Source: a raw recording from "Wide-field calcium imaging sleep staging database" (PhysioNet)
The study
The collection holds GCaMP recordings of 12 mice at 16.81 Hz, in 10 s epochs that the authors scored as wake, NREM, REM or artefact. Its title indicates it was made for sleep staging from wide-field calcium imaging.

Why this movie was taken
It is one minute of one recording of many, from mouse Ms3, picked to hold a change of state if there was one, not for what it shows. It is live wide-field GCaMP imaging of the whole dorsal cortex, as processed by the authors; single cells are not resolved. Single panel; front of the brain appears to be up; outside the brain is black. Mid-grey is baseline, white +1.6%, black -1.6%, one contrast for the whole movie. The whole-brain mean appears to have been removed, so shared slow waves are hidden and regions can look opposed. 504 frames cover 0 to 60 s (about 0.12 s each), each the mean of 2 and enlarged 4-fold. Scale and exact genotype not given; no stimulus stated. Authors' scores per 10 s: awake, NREM, NREM, awake, awake, awake.

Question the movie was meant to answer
How does the spatial and temporal pattern of cortical calcium signal compare between epochs scored as awake and as NREM sleep, if it differs at all?

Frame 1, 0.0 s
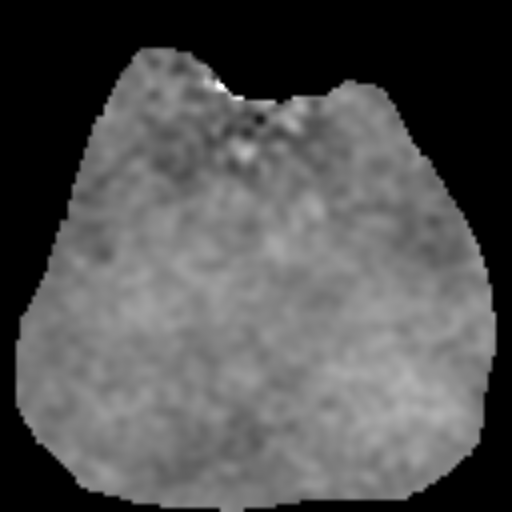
The mouse's dorsal cortex is in an epoch scored awake, and its regions differ only weakly in activity at this instant. Both hemispheres are in view, from frontal and motor areas through somatosensory to retrosplenial and visual areas at the back. GCaMP brightens when spiking and synaptic input raise calcium, so each point sums many cells and their processes, probably mostly neuronal.

From other work, cortical neurons in wakefulness are kept depolarised by acetylcholine, noradrenaline and thalamic input, and they fire in desynchronised, area-specific patterns. In NREM that drive falls, and cortical and thalamic networks alternate between active up states and silent down states, often as slow waves travelling across cortex. The recording can test whether the pattern changes as the scores pass from wake to NREM and back, but only in regional differences, because the shared signal appears to have been removed.

Most of the cortex now sits near baseline. Posterolateral cortex of one hemisphere is slightly above the mean, while frontal-lateral patches on both sides and the posterior midline are slightly below, a weak pattern that one frame cannot separate from noise. The sharp speckle at the frontal midline is probably vessel or edge signal, not neuronal activity.

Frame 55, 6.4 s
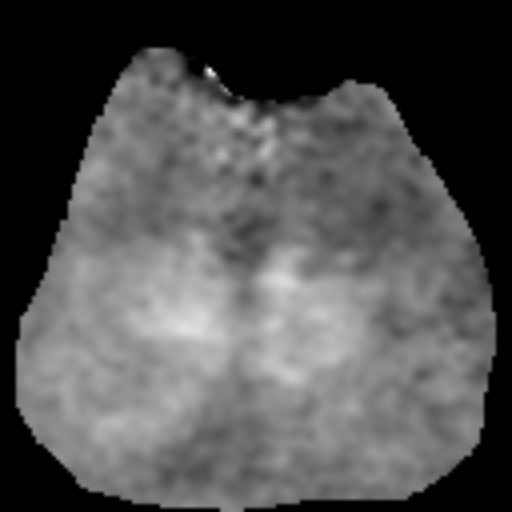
Medial parietal and posterior sensorimotor cortex, probably including hindlimb and trunk somatosensory areas, is now more active than the rest of cortex in both hemispheres. Earlier, somatosensory cortex of one hemisphere rose briefly (about 0.5% at 0.6–1.0 s), and at 1.8–2.0 s one lateral margin and the posterior edge flashed, probably with a small movement. Regional differences then stayed weak until posterior parietal or visual cortex fired on both sides at about 5.3 s and again, more strongly, at 6.1 s. By 6.4 s the activity has moved into two patches that flank the midline, with frontal cortex below the mean, more so in one hemisphere.

In other awake mice, fidgets and body movements drive much of the spontaneous neural and vascular signal (PMC8802326), through sensory feedback, motor commands and arousal, with callosal axons helping to link the hemispheres. That would fit this waking epoch, but no behaviour is shown. The frontal drop may be only relative, because a strong posterior rise lowers everything else once the mean is removed.

The dark midline gap is probably the sagittal sinus. Coarser speckle and a changed front edge leave some contribution from brain motion or blood absorption possible.

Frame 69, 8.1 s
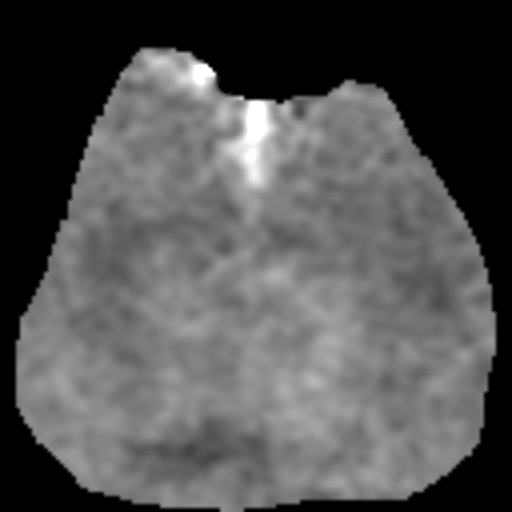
Medial parietal and posterior sensorimotor cortex is returning toward the rest of cortex, ending a bout of regional activity of about two seconds. Its paired patches persist through 7.3 s, weaken at 7.5 s and are nearly gone by 8.1 s. The fall on both sides together suggests that a shared drive is ending. A sharp-edged low opens for about 0.1 s along the posterior edge of one hemisphere at 7.4 s, passing the display limit, and the frontal edge changes with it. That is far too brief for neurons or GCaMP, so a movement or a jump in venous pressure, probably at the transverse sinus, accompanied the end of the bout; no behaviour is shown. A darker band across the motor cortex just in front, strongest at 6.8–7.3 s, fades with the patches, so part of it may be relative to the posterior rise.

The frontal midline instead brightens from 6.7 s and saturates by 7.4 s as a narrow streak with faint side branches. It follows the parietal rise by about 1.2 s, the delay expected of a blood-volume response, so it is probably the sagittal sinus and its tributaries with incompletely corrected absorption. Medial frontal neuronal activity cannot be excluded. The weaker posterior low that remains at 8.1 s lies on the same sinus, so venous signal is the more likely source.

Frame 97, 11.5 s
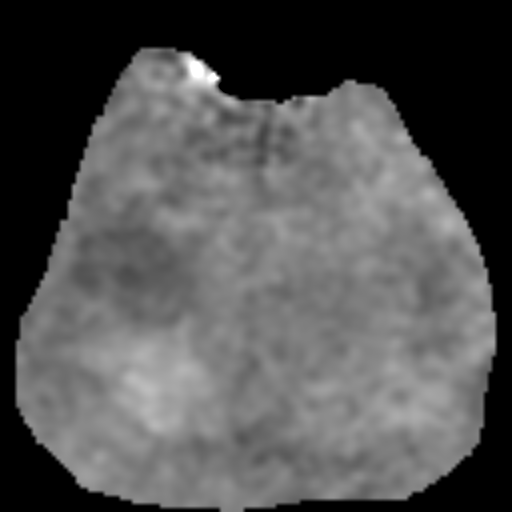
Sensorimotor cortex fires a second bilateral bout just before the epoch scored NREM begins at 10 s, and no abrupt change of pattern marks that boundary. At 9.2 s, patches on both sides of the midline, probably limb sensorimotor areas, rise above the mean, more strongly in one hemisphere. They lie further forward than the 6.4 s bout, fade through 10.4 s and are nearly gone by 10.9 s. Signals at the brain's edge appear with them and the frontal streak breaks up, so a body movement probably accompanied this bout; motion may therefore also have contributed to the streak, beyond the vascular account given earlier.

By 11.5 s, posterior parietal or visual cortex of one hemisphere is more active, with a fainter counterpart opposite, while lateral somatosensory cortex just ahead falls below the mean. This could be a local NREM up state beside a less active area, but one such pattern does not distinguish sleep from quiet wakefulness.

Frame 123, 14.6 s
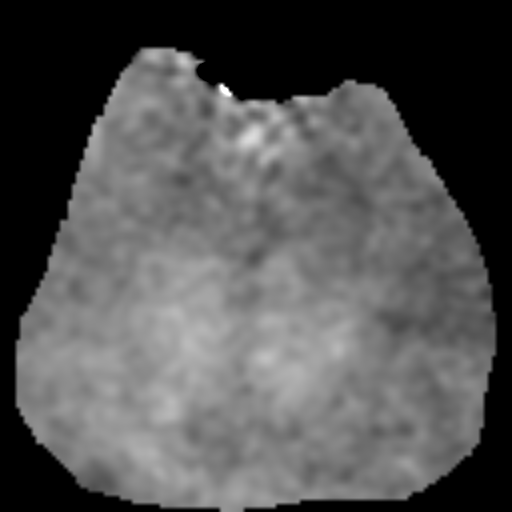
Within the epoch scored NREM, posterior parietal or visual cortex fires in brief bilateral pulses, and medial parietal and posterior sensorimotor cortex then becomes more active than the rest. The patch of 11.5 s was gone within about a quarter of a second. After a faint sensorimotor rise at 11.7–12.3 s, posterior cortex pulses again at 13.1 and 13.8–14.0 s, reaching 0.6–0.7% in one hemisphere and about half that in the other, with little regional contrast between the pulses. By 14.4 s the activity lies beside the midline on both sides, where it stays through 14.6 s, with frontal cortex and one lateral somatosensory area below the mean.

Pulses this short, about 0.7 s apart, fit local up states at a delta interval ended by neurons falling silent together, although two pulses do not establish a rhythm and the awake pair at 5.3 and 6.1 s was similar. One lateral margin and the posterior edge flash at 14.3 s, just as the medial areas rise, so a twitch with sensory feedback is as likely a cause of that rise as another up state.

The territory closely matches that of the awake bout at 6.4 s, but the rise is weaker. Shared connectivity could recruit it in both states, so location alone does not mark sleep.

The frontal midline goes from dark at 11.9–12.5 s to bright by 13.5 s, probably through vascular change or motion.

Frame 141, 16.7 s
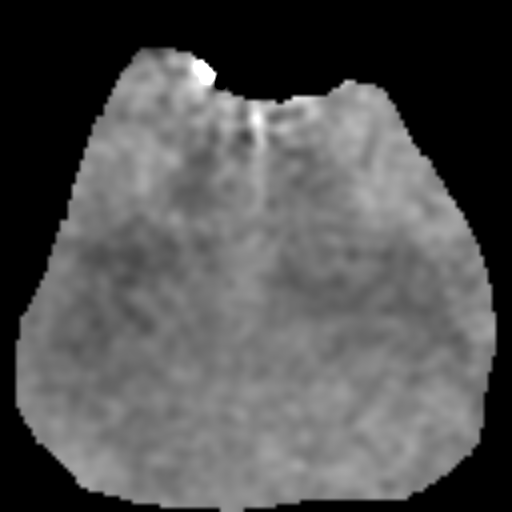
Medial parietal and posterior sensorimotor cortex loses its raised activity, and by 16.7 s the pattern has partly reversed. The rise weakens from 14.9 s, narrows toward the posterior midline by 15.3–15.6 s and is almost gone by 16.3 s. Lower activity, already present over motor cortex at 15.3 s, extends into lateral somatosensory cortex on both sides, while frontolateral cortex rises slightly above the mean at 16.7 s.

A withdrawal of shared thalamocortical drive, or more neurons entering down states, could lower both sides together. The change takes more than a second, so it is probably not a single slow wave but a slower swing in excitability, smoothed by GCaMP decay. Part of the frontolateral rise may be only relative.

At 16.0 s a band along the posterior edge brightens and vanishes by 16.3 s, while the frontal midline streak sharpens, breaks up and re-forms. Brain motion or a vascular change fits this better than neuronal activity; a brief twitch or arousal within NREM is possible but not shown.

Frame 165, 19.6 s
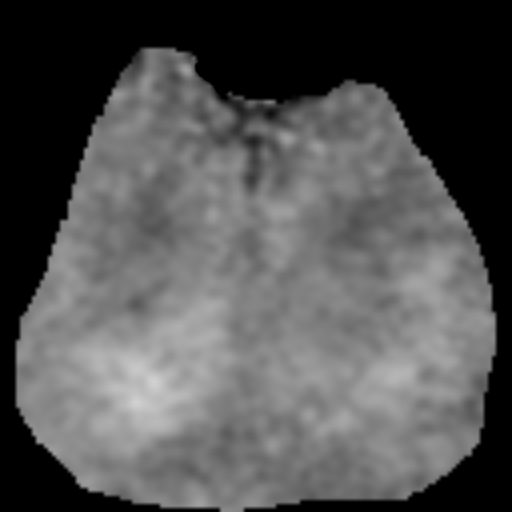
Still within the epoch scored NREM, a sensorimotor low gives way to two posterior bursts, each stronger in the same hemisphere. The low over lateral somatosensory cortex deepens at 17.2 s, then recovers sooner on one side. On the other it lingers to 18.1 s, so the two hemispheres are not tightly locked. Regional differences are small at 18.6 s. Posterior parietal or visual cortex then rises on both sides from 18.85 s, peaks at about 19.0 s (0.9% in one hemisphere, 0.4% in the other) and is back near the mean by 19.2–19.4 s. By 19.6 s a second burst is building in the same place, while motor and anterior somatosensory areas fall below the mean.

This repeats the pattern and the roughly 0.7 s spacing of the 13.1 and 13.8 s pulses. Successive local up states separated by down states, linked across the callosum, would explain both the quick rise and the near-complete return between bursts. The interval is in the delta range, but pairs of pulses are too few to prove a rhythm, and spontaneous bursts in quiet wakefulness could look similar.

The frontal midline streak inverts from bright to dark by 18.6 s, keeping its vessel shape, which favours blood absorption or motion over neuronal activity. No edge flash accompanies the bursts, so movement is an unlikely cause of them.

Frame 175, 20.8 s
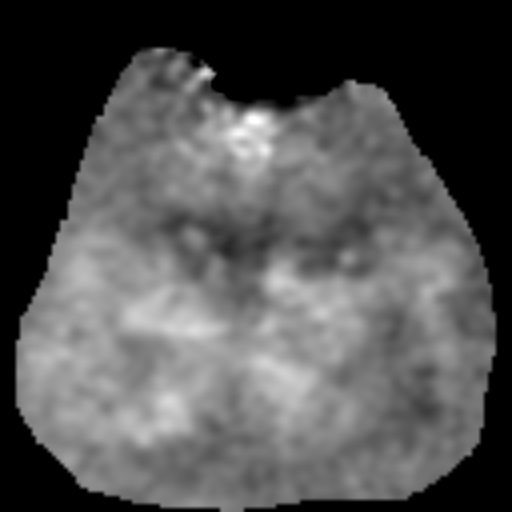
Within continuing NREM, a brief posterior burst gives way to a broader split, with parietal and posterior sensorimotor cortex above the mean and medial motor cortex below it. The dominant posterior parietal or visual area peaks at 19.8 s, extends medially with a weaker counterpart opposite at 19.9 s, and has largely lost its focus by 20.2 s. This rise and fall in under a second fits a local up state ending as its neurons fall silent together, though quiet waking could produce it too.

From 20.2 s, medial parietal and sensorimotor patches emerge in both hemispheres while the motor low deepens, and both persist to 20.8 s. The motor low may be partly relative. With the frontal midline brightening by 20.8 s, the sequence resembles the awake bout at 6.4–7.5 s, so a micro-arousal or twitch is possible but not shown. The patches' sharp borders and imperfect mirroring, and small ringed spots in the motor low, suggest that vessels or brain motion also contribute.

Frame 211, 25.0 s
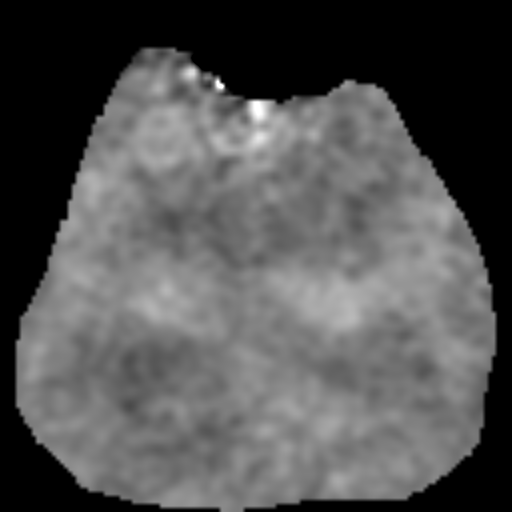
Still within the epoch scored NREM, somatosensory and adjoining parietal cortex holds raised activity for about four seconds, with brief pulses on top, then winds down. In the stronger hemisphere it stays above about 0.5% until 24.9 s, surging at 21.5, 22.3–22.4 and 23.6 s. The opposite area is usually weaker, yet nearly equals it at 22.4 s and again from 24.8 s, while motor cortex and the posterior midline, probably retrosplenial or medial visual cortex, lie below the mean. Visual cortex adds its own short pulse at 21.9 s, mainly in the stronger hemisphere. By 25.0 s, faint, nearly matched patches remain, and the cortex just behind has been below the mean since about 23.9 s, more so on the stronger side.

This outlasts a typical single up state. Repeated bursts summed by GCaMP could sustain it, and the surges favour that; a brief arousal, which a 10 s score could hide, also remains possible. No edge flash like those at 9.1 or 14.3 s appears, so a movement is less likely.

The ringed spots keep their places until they fade around 24.3–25.0 s, as the motor low weakens, and they have the same layout as in the awake bout at 6.4–7.3 s. A pattern that waxes and wanes over seconds at fixed vessels and skull marks fits a blood-volume change better than brain displacement, and it probably contributes to the motor low.

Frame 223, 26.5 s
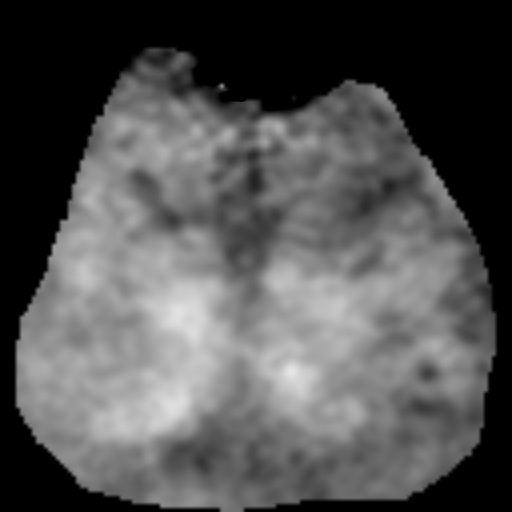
Late in the epoch scored NREM, posterior cortex is recruited in a short bilateral pulse, then takes part in a sudden, much broader bilateral rise. The somatosensory patches linger while visual or posterior parietal cortex stirs faintly in one hemisphere at 25.5 s and then pulses clearly on both sides at 25.9 s, persisting slightly longer in one hemisphere and largely subsiding by 26.1 s. The broad rise follows from 26.4 s, about 0.7 s after the pulse, an interval close to that of the pairs at 13.1–13.8 and 19.0–19.7 s. This would fit an up state followed by a larger one at a delta-like interval, although so few pulses do not establish a rhythm.

Between 26.4 and 26.5 s, medial parietal, posterior sensorimotor and visual areas brighten together, which suggests a shared drive such as a brief arousal or a large synchronous up state. It resembles the awake bout at 6.4 s, but extends further back.

At that same moment the midline and branching frontal lines darken, dark spots appear laterally in one hemisphere and the front edge changes. Vessel signal, perhaps with brain motion, therefore probably contributes, so a twitch is plausible but not shown.

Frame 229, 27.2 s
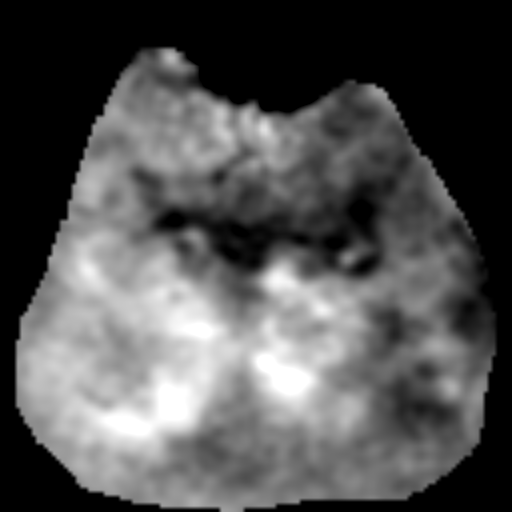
Late in the epoch scored NREM, the broad posterior activation grows and shifts its focus among areas. Medial parietal or hindlimb sensorimotor cortex of one hemisphere peaks at 26.6–26.7 s and then dims, while an arc of visual and posterior parietal cortex behind it stays high. The opposite medial posterior area strengthens last, by 27.2 s, as the first area partly recovers. This staggered recruitment fits overlapping local bursts on a shared excitatory drive, probably a brief arousal or movement, although a propagating up state remains possible. Arousal could be building before the next score of awake at 30 s.

Motor cortex, already below the mean, falls by more than 1% to its lowest at about 27.2 s. In other mice, muscle-defined micro-arousals shorter than 5 s lower motor cortex firing on average (PMC13183868), so a real neuronal decrease is possible beside a relative one. The sharp dark band crosses the midline without a break, however, and the ringed spots reappear beside it in the same layout as in the awake bout at 6.4–7.3 s and at 20.8 s. A change that returns to the same vessels or suture line and lasts for seconds is more likely a blood-volume signal than a passing displacement, and it probably adds to the low. The frontal midline loses its dark streak between 26.7 and 27.0 s, but it flickers throughout the recording, so this does not separate motion from blood.

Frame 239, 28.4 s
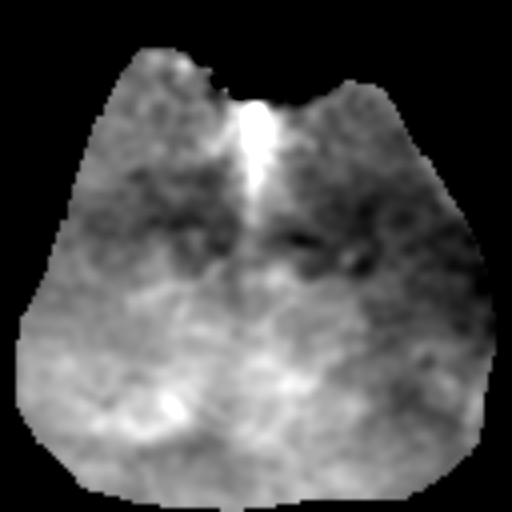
Still within the epoch scored NREM, posterior cortex holds its raised activity for about another second, then loses it quickly. The arc of visual and posterior parietal cortex in one hemisphere stays above 1% through 28.2 s and shrinks to a small focus by 28.4 s, while the opposite medial area fades more gradually from about 27.8 s. At 27.8–28.0 s one lateral margin flashes bright and the posterior edge of the other hemisphere darkens for two or three frames, as during the awake bouts at 7.4 and 9.1 s, so a movement probably occurs here, still two seconds before the awake score. The activation began more than a second earlier, so it is not simply feedback from that movement. A plateau this long, in nearly fixed places, weakens the case for a single travelling up state and better fits sustained drive, perhaps a brief arousal that leads into movement, with GCaMP smoothing repeated bursts. Behaviour is not shown.

Lateral somatosensory cortex of the weaker hemisphere falls further below the mean by 28.0 s. The sharp motor band softens into a broader low as the posterior rise ends, so that low is probably part relative.

The frontal midline brightens from 27.4 s and extends backward over a second. Its delay of about 1.2 s behind parietal cortex matches that of the awake bout at 6.4 s and favours a delayed blood response in the sagittal sinus.

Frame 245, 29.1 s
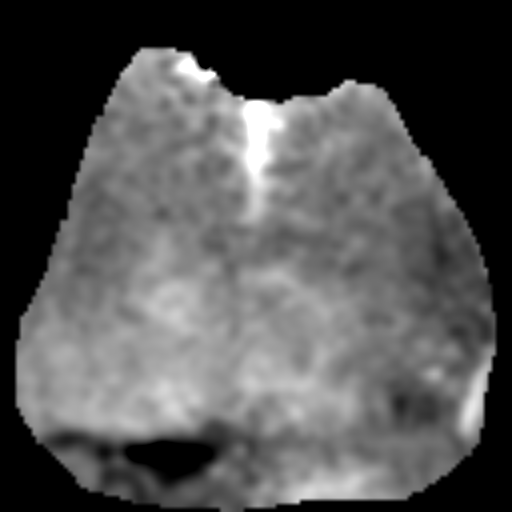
Near the end of the epoch scored NREM, the cortex loses most of the split between active posterior areas and less active motor areas. The visual and posterior parietal focus in one hemisphere dims by 28.6–28.7 s, and the motor low fades with it, almost gone by 29.0 s, which supports that low being partly relative. Medial parietal and sensorimotor cortex stays slightly above the mean on both sides, as expected if shared drive is waning and GCaMP is decaying.

From 28.9 s a sharp-edged low opens at the back of that hemisphere and passes the display limit by 29.0 s, while the opposite posterior edge and its lateral margin brighten. This cortex was near the mean, so neuronal silencing is unlikely to produce so deep and sharp a drop. Brain displacement, with vessels such as the transverse sinus shifting beneath the edge, fits better. A movement before the awake score at 30 s is plausible but not shown.

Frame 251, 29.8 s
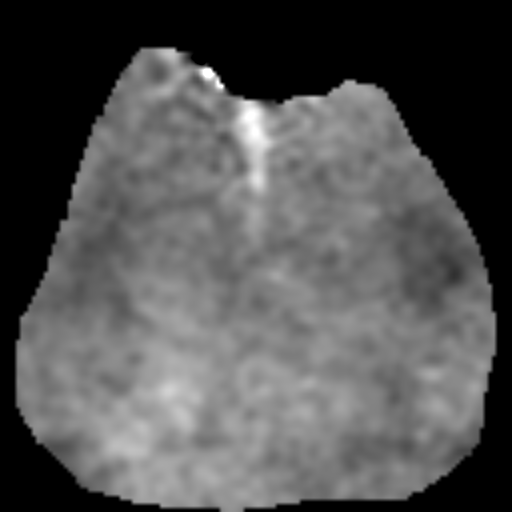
In the last second of the epoch scored NREM, the brain probably shifts back into place after a brief movement, while the cortex beneath settles into a weak bilateral pattern. The sharp posterior low and the bright opposite margins hold together until about 29.5 s, then fade within about 0.3 s, and the low is gone by 29.8 s. Such a joint, rapid reversal strengthens the case for displacement or a venous change over neuronal silencing. The frontal midline broadens until 29.5 s and narrows as the posterior low disappears, so motion probably adds to its vascular signal.

Visual or posterior parietal cortex in front of the low does not simply decay. It had fallen to about 0.3% by 28.9 s, rises again to about 0.8% at 29.6 s, mainly in the same hemisphere, and then weakens to faint patches by 29.8 s. A further local burst, perhaps from movement feedback, could do this, but its timing with the edge signals leaves displacement as an alternative. Lateral somatosensory cortex lies below the mean on both sides. This low outlasts the edge signals, so reduced or relatively lower neuronal activity is a better explanation there. A movement could accompany waking, but neither behaviour nor a clear cortical switch is shown.

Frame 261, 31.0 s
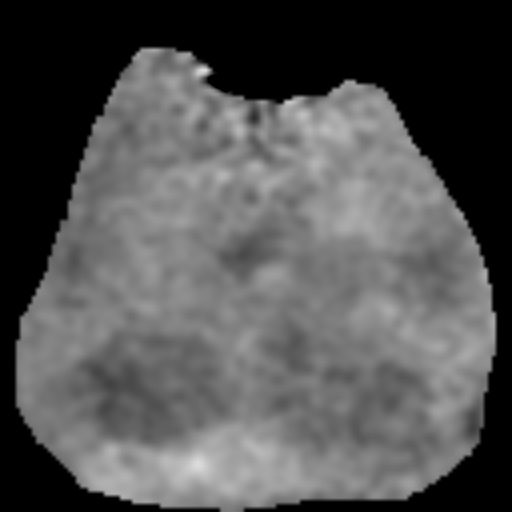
As the score changes to awake, posterior parietal and visual areas swing from slightly above the mean to below it in both hemispheres. Laterally placed lows appear by 30.4 s, and one side deepens and spreads medially by 31.0 s. Loss of the recent excitatory drive, with neurons firing less, would fit this paired change, as would delayed blood absorption after the strong posterior activation of 26–28 s. Sensorimotor and frontal areas rise only faintly, and the lateral somatosensory lows soften, so activity is redistributed without a clear wake signature.

The cortex along the posterior edge, mostly in one hemisphere, brightens from 30.1 s, saturates around 30.4–30.7 s and then dims. The low in front keeps deepening as this band fades, so it is not simply its counterpart. Retrosplenial or medial visual activity could contribute to the band, but a dark corner beside it and the break-up of the frontal streak suggest displacement or sinus signal. The brain may therefore not have fully settled at 29.8 s.

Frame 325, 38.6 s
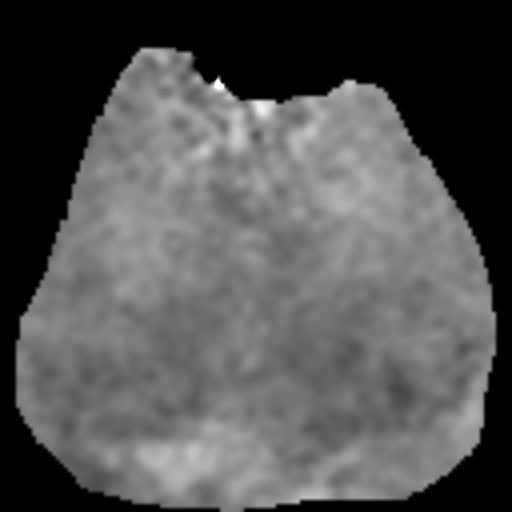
Now in epochs scored awake, the cortex first loses most of its regional contrast, then shifts toward relatively higher frontal and lower posterior activity. The posterior low of 31.0 s ends by about 32.1 s in one hemisphere but lingers at about -0.2% in the other throughout. At 31.9–32.1 s one lateral margin and the posterior edge flash, so a movement probably accompanied the uneven recovery. The return over about a second fits neuronal firing picking up again or the passing of a delayed blood response.

From about 36.4 s, anterior sensorimotor cortex rises on both sides, reaching about 0.5–0.6% at 36.7–36.9 s, while parietal and lateral posterior areas lie below the mean; a weaker version remains at 38.6 s. A bright strip flashes along one posterolateral margin at 37.3 s, about half a second after the cortical peak. That order would fit motor drive for a forelimb, face or whisker movement, although the posterior low may be partly relative and behaviour is not shown.

The posterior-edge band mostly persists, which favours a slower sinus signal or lasting offset over brief displacement. No posterior burst like those of the NREM epochs appears; posterior cortex never exceeds about 0.25%.

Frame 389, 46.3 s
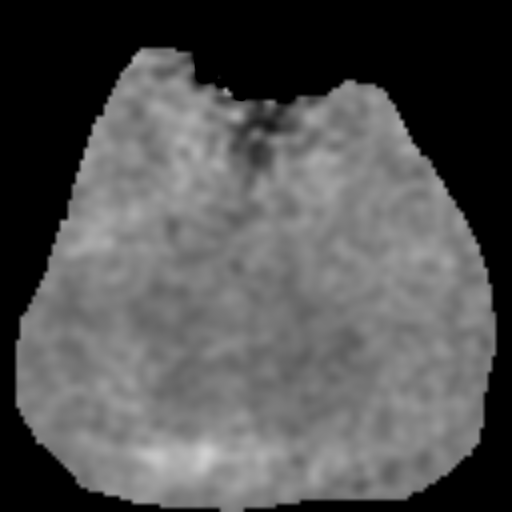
In this awake-scored stretch, the mouse probably makes a vigorous movement, after which medial parietal and posterior sensorimotor cortex drops below the mean twice on both sides. Regional contrast is weak until 41.4 s. At 41.5–41.9 s one posterolateral margin and the frontal edge saturate, a mottled low runs along that margin, and the frontal midline flashes as a beaded streak, all within half a second. Anterior sensorimotor cortex is modestly raised throughout, before and during the flash. Such fast, edge-bound signals fit brain displacement or a surge of venous pressure, since even twitches can raise intracranial pressure sharply in mice (PMC8802326).

Matched lows then flank the midline at 43.2–43.9 s, reaching about -0.5%, ease, and return at 45.0–45.9 s as anterior sensorimotor cortex rises to 0.4–0.6%. By 46.3 s they are faint. This territory was repeatedly raised in the NREM epochs, so here its neurons may be firing less than other areas during active waking. A relative drop from mean removal, or delayed blood absorption after the movement, could also produce the lows.

The posterior-edge band, almost gone at 41.2 s, is bright again by 42.5 s, so the lasting offset suggested earlier is unlikely. The frontal midline goes from bright to dark by 46.3 s, as expected of vessel or motion signal.

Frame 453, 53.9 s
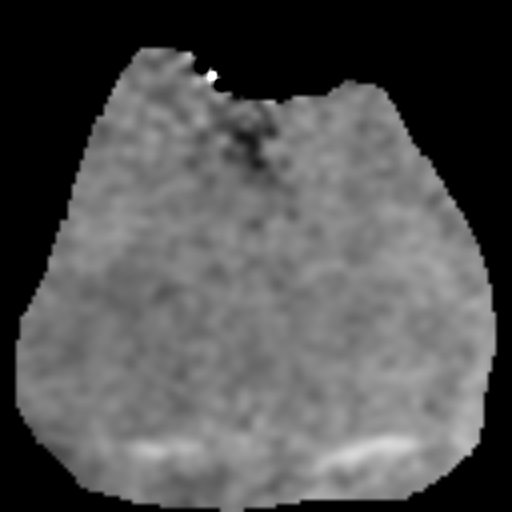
The awake-scored cortex keeps weak regional contrast, interrupted by modest bilateral drops. Medial parietal lows return briefly at 46.7–47.2 s and disappear as one posterolateral margin and the frontal edge flash at 47.5 s, probably with a movement. Medial parietal cortex is only slightly below the mean at 48.8 s. A broader low in somatosensory and adjoining parietal cortex then builds from about 51.3 s into paired patches by 52.5 s, up to -0.4% in one hemisphere and -0.3% in the other, further lateral than at 43.8 s, and is mostly gone by 53.9 s. Neurons on both sides may lose shared thalamic or callosal drive together, but delayed blood absorption or a relative drop remains possible.

No parietal or posterior burst appears, unlike in the NREM epochs, although the awake bout at 6.4 s shows that wakefulness does not exclude one.

By 53.9 s sharp bands arch along both posterior margins, the second newly bright. This paired shape suggests the transverse sinuses, making retrosplenial or visual activity a less likely source of the earlier band. The frontal midline repeatedly switches between dark and bright without a matching cortical change, as vessel or motion signal would.

